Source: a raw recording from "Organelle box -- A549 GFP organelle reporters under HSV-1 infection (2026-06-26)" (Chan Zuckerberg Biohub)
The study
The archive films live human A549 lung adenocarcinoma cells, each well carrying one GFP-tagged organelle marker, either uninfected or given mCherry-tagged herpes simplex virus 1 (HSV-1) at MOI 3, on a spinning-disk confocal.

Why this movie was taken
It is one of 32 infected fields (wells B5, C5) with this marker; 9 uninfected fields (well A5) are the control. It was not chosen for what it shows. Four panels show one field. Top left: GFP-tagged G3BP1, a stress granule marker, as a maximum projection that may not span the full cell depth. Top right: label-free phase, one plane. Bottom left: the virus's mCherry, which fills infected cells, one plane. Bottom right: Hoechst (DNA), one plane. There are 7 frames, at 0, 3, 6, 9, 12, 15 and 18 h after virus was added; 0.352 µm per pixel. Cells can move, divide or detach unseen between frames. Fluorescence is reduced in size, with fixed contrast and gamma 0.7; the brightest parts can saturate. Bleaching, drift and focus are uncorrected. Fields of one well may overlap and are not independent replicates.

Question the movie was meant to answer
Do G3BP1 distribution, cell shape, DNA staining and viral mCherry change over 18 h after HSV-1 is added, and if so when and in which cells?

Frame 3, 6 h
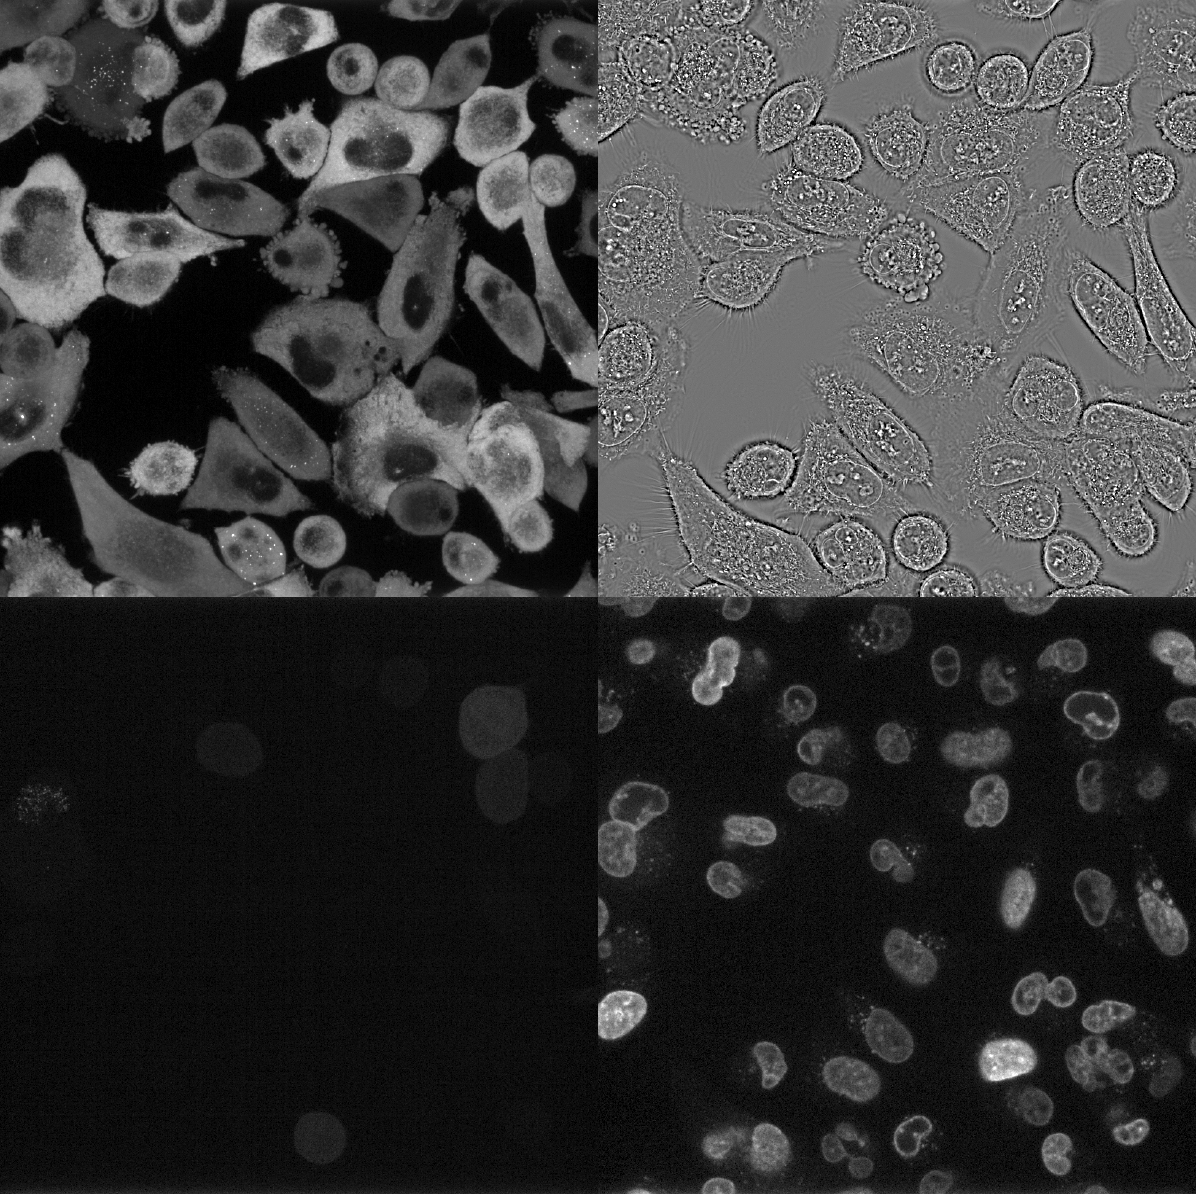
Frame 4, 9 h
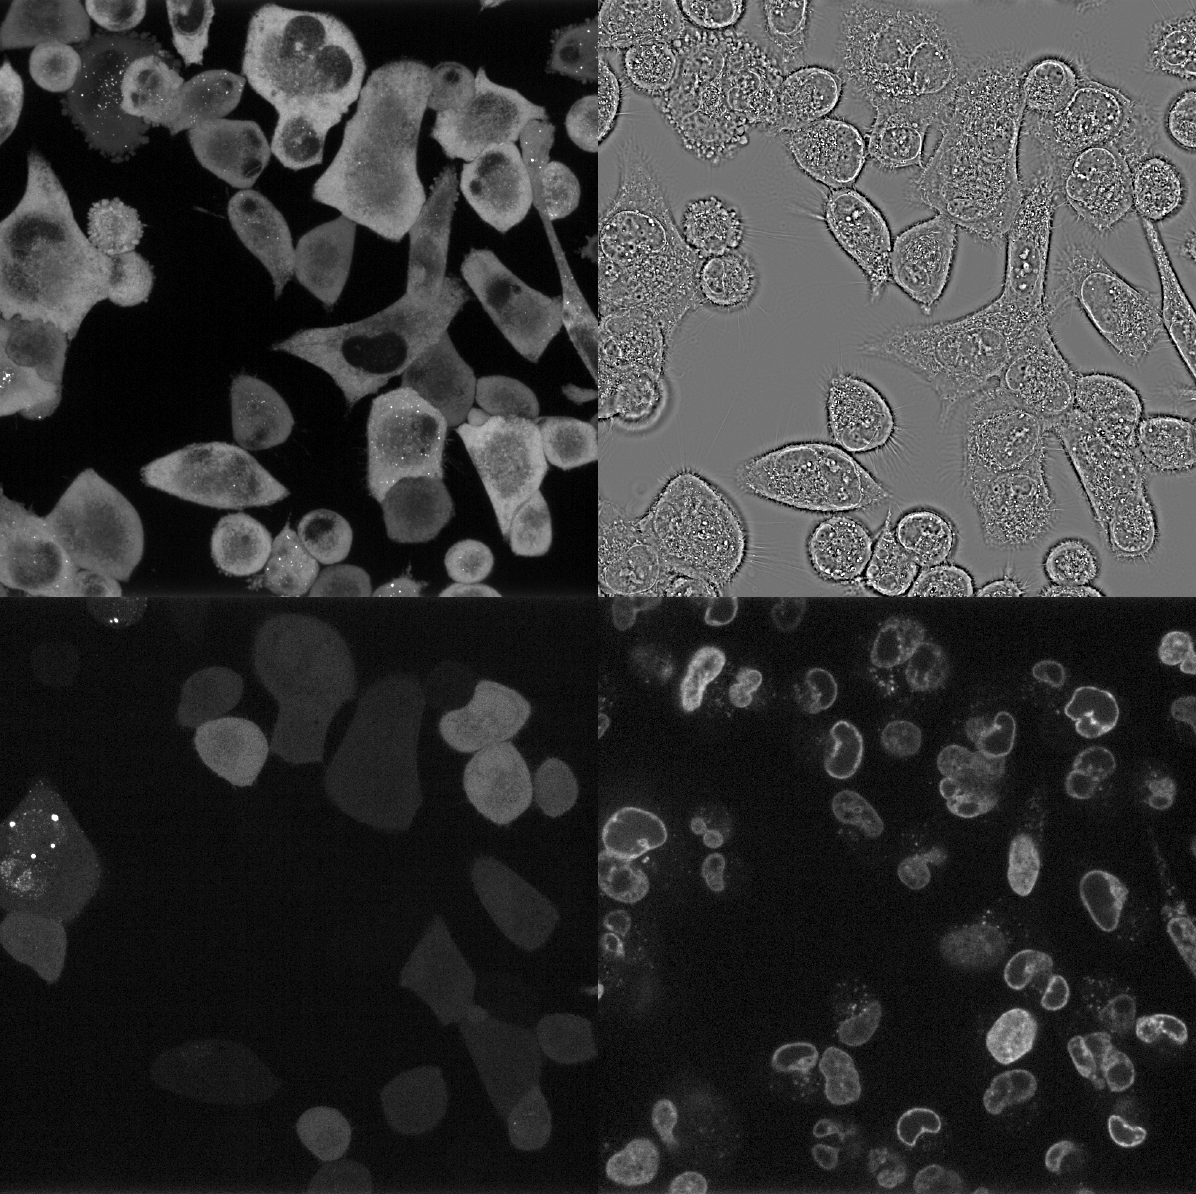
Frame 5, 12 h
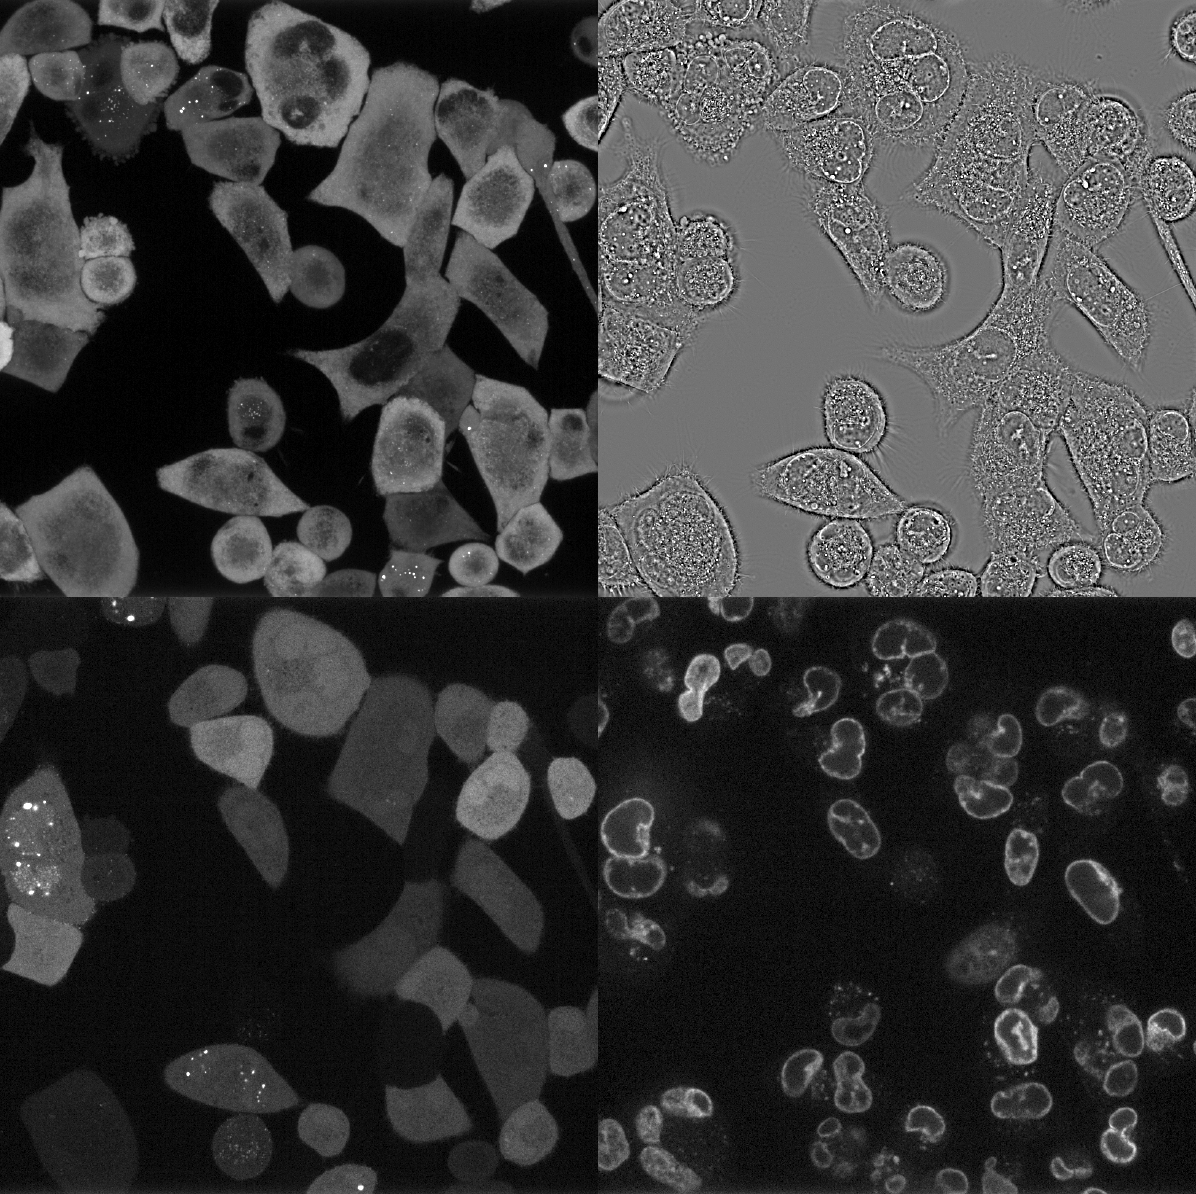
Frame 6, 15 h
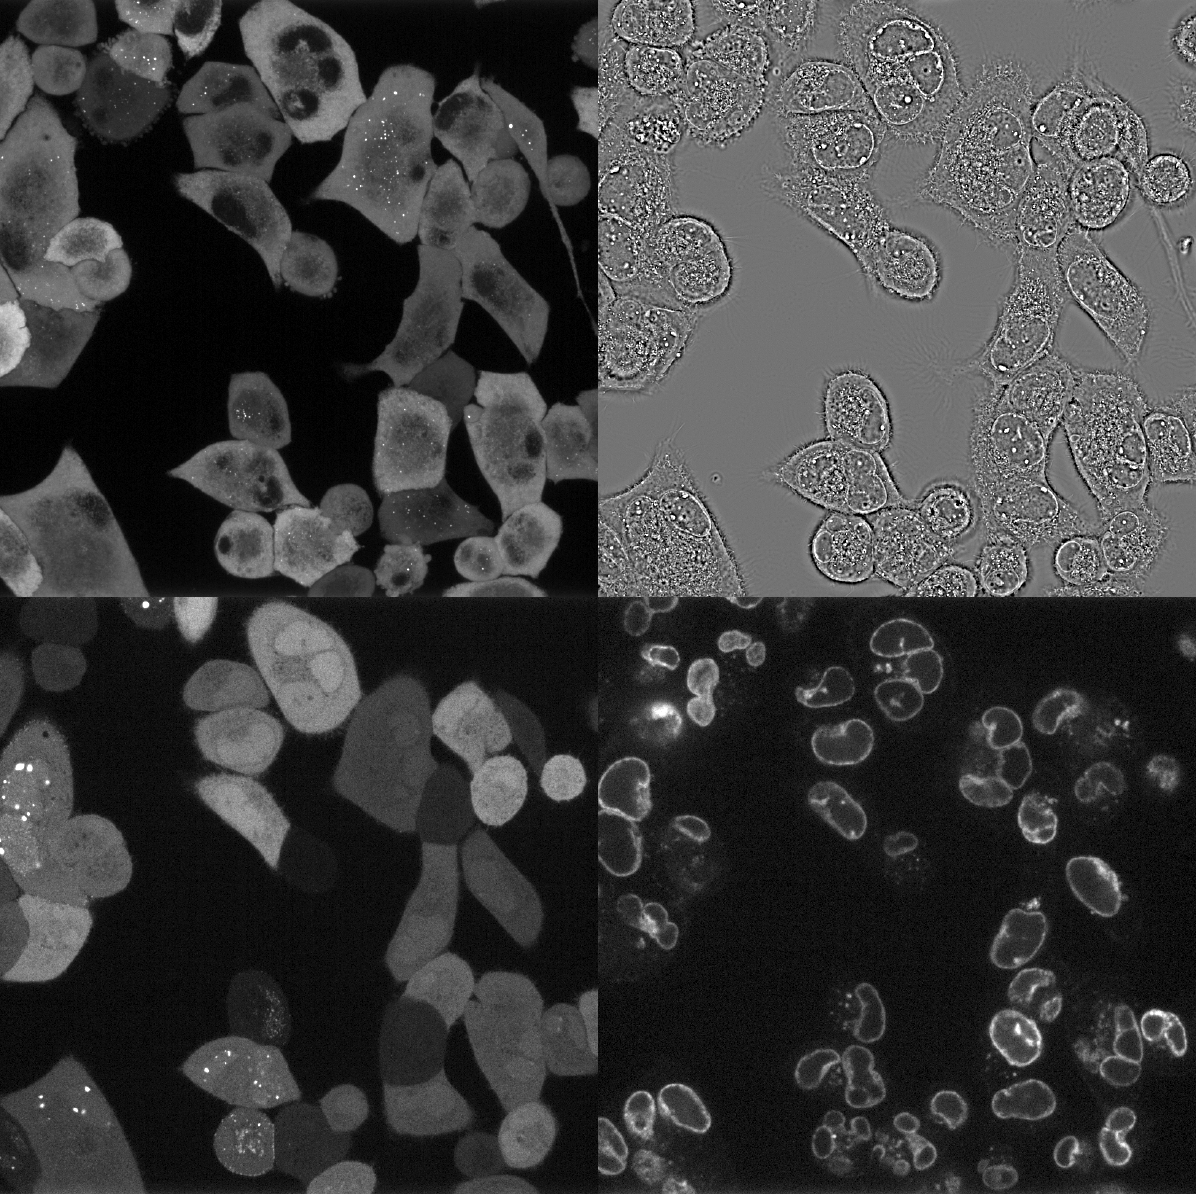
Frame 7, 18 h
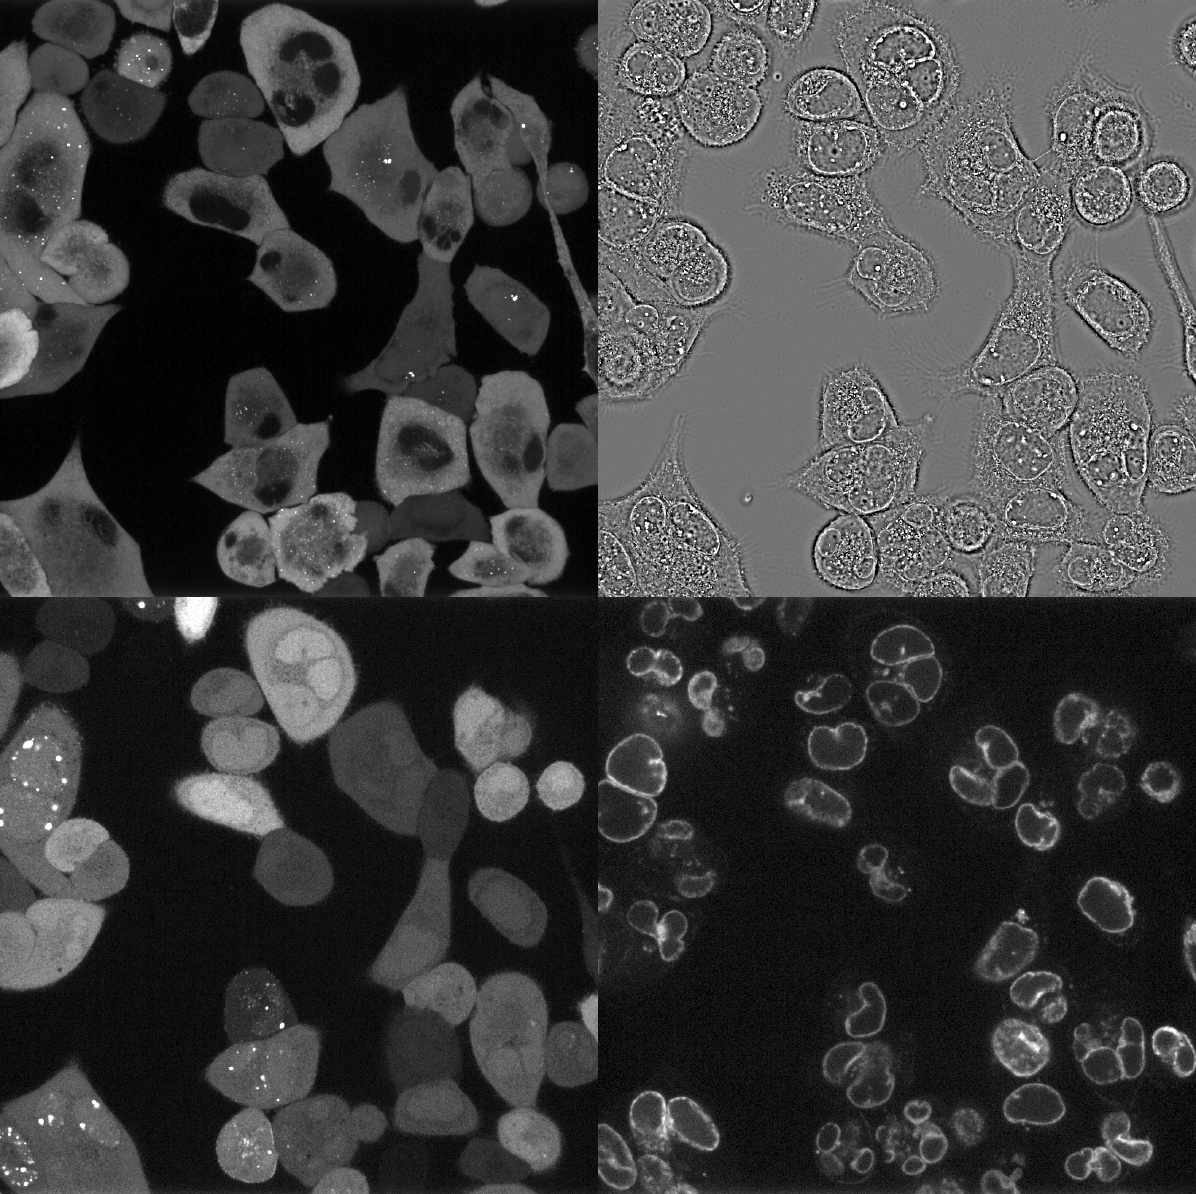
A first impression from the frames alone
Bright mCherry foci, mostly intranuclear, form in only some infected cells and can precede clear cell-wide reporter. Seen: specks lie over a rimmed nucleus of the binucleate cell at 6 h, when the rest of that cell is barely above background. By 12-18 h, larger spots fill nuclei in a few cells. Equally bright or brighter positive cells, including the multinucleate cell and the bright elongated cell, stay smooth, so the spots do not simply track reporter level. The spots have no matching G3BP1 puncta. Inference: they could be viral protein or capsid-related assemblies, reporter aggregates, or mCherry held in nuclear bodies, marking a distinct infection state. Soluble mCherry would not be expected to concentrate this way. One mCherry plane cannot fully prove they are inside the nucleus.

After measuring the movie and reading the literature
Virus reporter forms nuclear spots in some cells
In about a quarter of herpes-infected nuclei the red virus label shows bright spots, mostly over the nucleus, while many equally red neighbours look even in the one plane imaged.

Untested first: what the mCherry is fused to, what the foci contain, and their exact depth. None can be tested on these data. Asynchrony between nuclei of one cell was followed in one cell only.

HSV-1 replicates and builds capsids in the nucleus. A soluble reporter should tint the whole cell, and the record says mCherry 'fills infected cells'. Here some cells also carry bright foci. In the main movie they rise from 0 at 0-3 h to 7 at 6 h and 54 at 18 h, 43 of those over nuclei. In four infected fields from two wells, 47 of 197 positive nuclei have at least two foci at 18 h, and 373 of 550 foci at 12 and 18 h lie over nuclei against 183 expected. The other 177 do not; some are mask failures, some look cytoplasmic. All 3 other infected movies opened show foci. Neither uninfected movie does, apart from one debris-like speck.

Foci can appear before clear haze, but this is the exception: 7 of 128 foci-bearing nucleus-frames, in 2 of 4 fields. Of 12 tracked nuclei that formed foci later, 7 had haze first. Foci do not simply follow reporter level, yet they are not independent of it: rank correlation 0.17, and foci nuclei are somewhat brighter and larger. At 12 h, 22 of 42 strongly marginated nuclei are clearly red without detected foci. Because mCherry is one plane, some smooth nuclei may hold foci elsewhere.

Projection, gamma and resizing do not explain the foci: mCherry is not projected, uninfected fields processed the same way are empty, and GFP (which is projected) has no copy. Single-plane sampling could exaggerate the smooth class.

In one binucleate cell the nucleus with marginated chromatin is speckled at 6 h and its partner at 9 h. That hints at local control by each nucleus, but across pooled nuclei margination does not predict foci (p=0.28), so I give it low probability.

The best explanation is a viral, probably capsid-protein, assembly (about 60%, inferred). Nagel and colleagues describe grainy and aggregate nuclei with fluorescent VP26. A mixed or recombined stock would explain smooth cells and one nearly foci-only cell, as in a deliberate pseudorabies mixture, but only 1 of 47 foci nuclei at 18 h is so haze-poor; a single fusion that aggregates in some cells remains as good. A 'distinct infection state' is not shown. The construct's name, a plaque-purified stock, and VP5, VP26 and ICP8 staining with z-stacks would settle it. For archive users, mCherry is not always an even cell fill.

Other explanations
1. One virus, one fusion, aggregating in some cells or late: about 35%, overlapping the capsid explanation. For: 12 of 31 tracked later-positive nuclei gained >=2 foci by 18 h, and in field_B_5_10 none of 5 stayed free of foci; Nagel shows such variation. Against: 14 of 31 tracked later-positive and 4 of 8 tracked early-bright nuclei had no detected focus in any frame 9-18 h.
2. Soluble mCherry aggregating or held in nuclear bodies: about 18%. For: foci nuclei have more diffuse signal (p=0.005); 7 of 12 tracked had haze first. Against: 7 of 128 nucleus-frames have foci with very little haze; Nagel Table 1 lists PML as degraded.
3. Tagged regulatory or replication protein: about 15%. For: early grains sit in Hoechst-poor zones. Against: late discrete spots.
4. Lysosomes, debris or surface virus: about 5% for nuclear foci; may explain some of the 177 of 550 non-nuclear foci.
5. Bleed-through, hot pixels, focus, display: <2%. Out-of-plane loss could, however, inflate the smooth class.

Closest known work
Nearest: PMC3432071 (opened; Nagel 2012), HSV-1 with fluorescent VP26: single, grainy and aggregate nuclei, depending on tag, cell type and time. Same: nuclear grains and aggregates in a subset. Differs: Vero cells, fixed time points, known tag. Left as new: only the live sequence in A549 cells with this archive's reporter, beside cell-filling signal.
PMC3116869 (opened): deliberately mixed pseudorabies infection in neurons; VP26-mRFP nuclear puncta versus cell-filling dTomato. Same patterns, different virus and known mixture.
PMC5977239 (opened): earlier VP26 tags aggregate, some revert to non-fluorescent. PMC2913958 (opened): GFP-UL35 nuclear puncta. PMC12716837 (opened): eYFP-VP26 puncta as capsids. PMC6832731 (abstract only): chromatin margination and capsid localisation.

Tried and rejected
First spot detector fired on cell edges, replaced. Preference for the nuclear edge: not found. Margination as predictor of foci: not found (p=0.28). Strict independence from reporter level: rejected; weak positive link (p=0.017, p=0.005 at 18 h). Foci before haze as a general rule: rejected (1 of 12 tracked). Linking kept only 9-13 tracks per field. Saturation at 18 h can hide foci, so smooth nuclei were rechecked at 12 h. Not run, call budget spent: a count of asynchronous nuclei in all multinucleate cells, and opening more fields. Last literature search refused, none left.

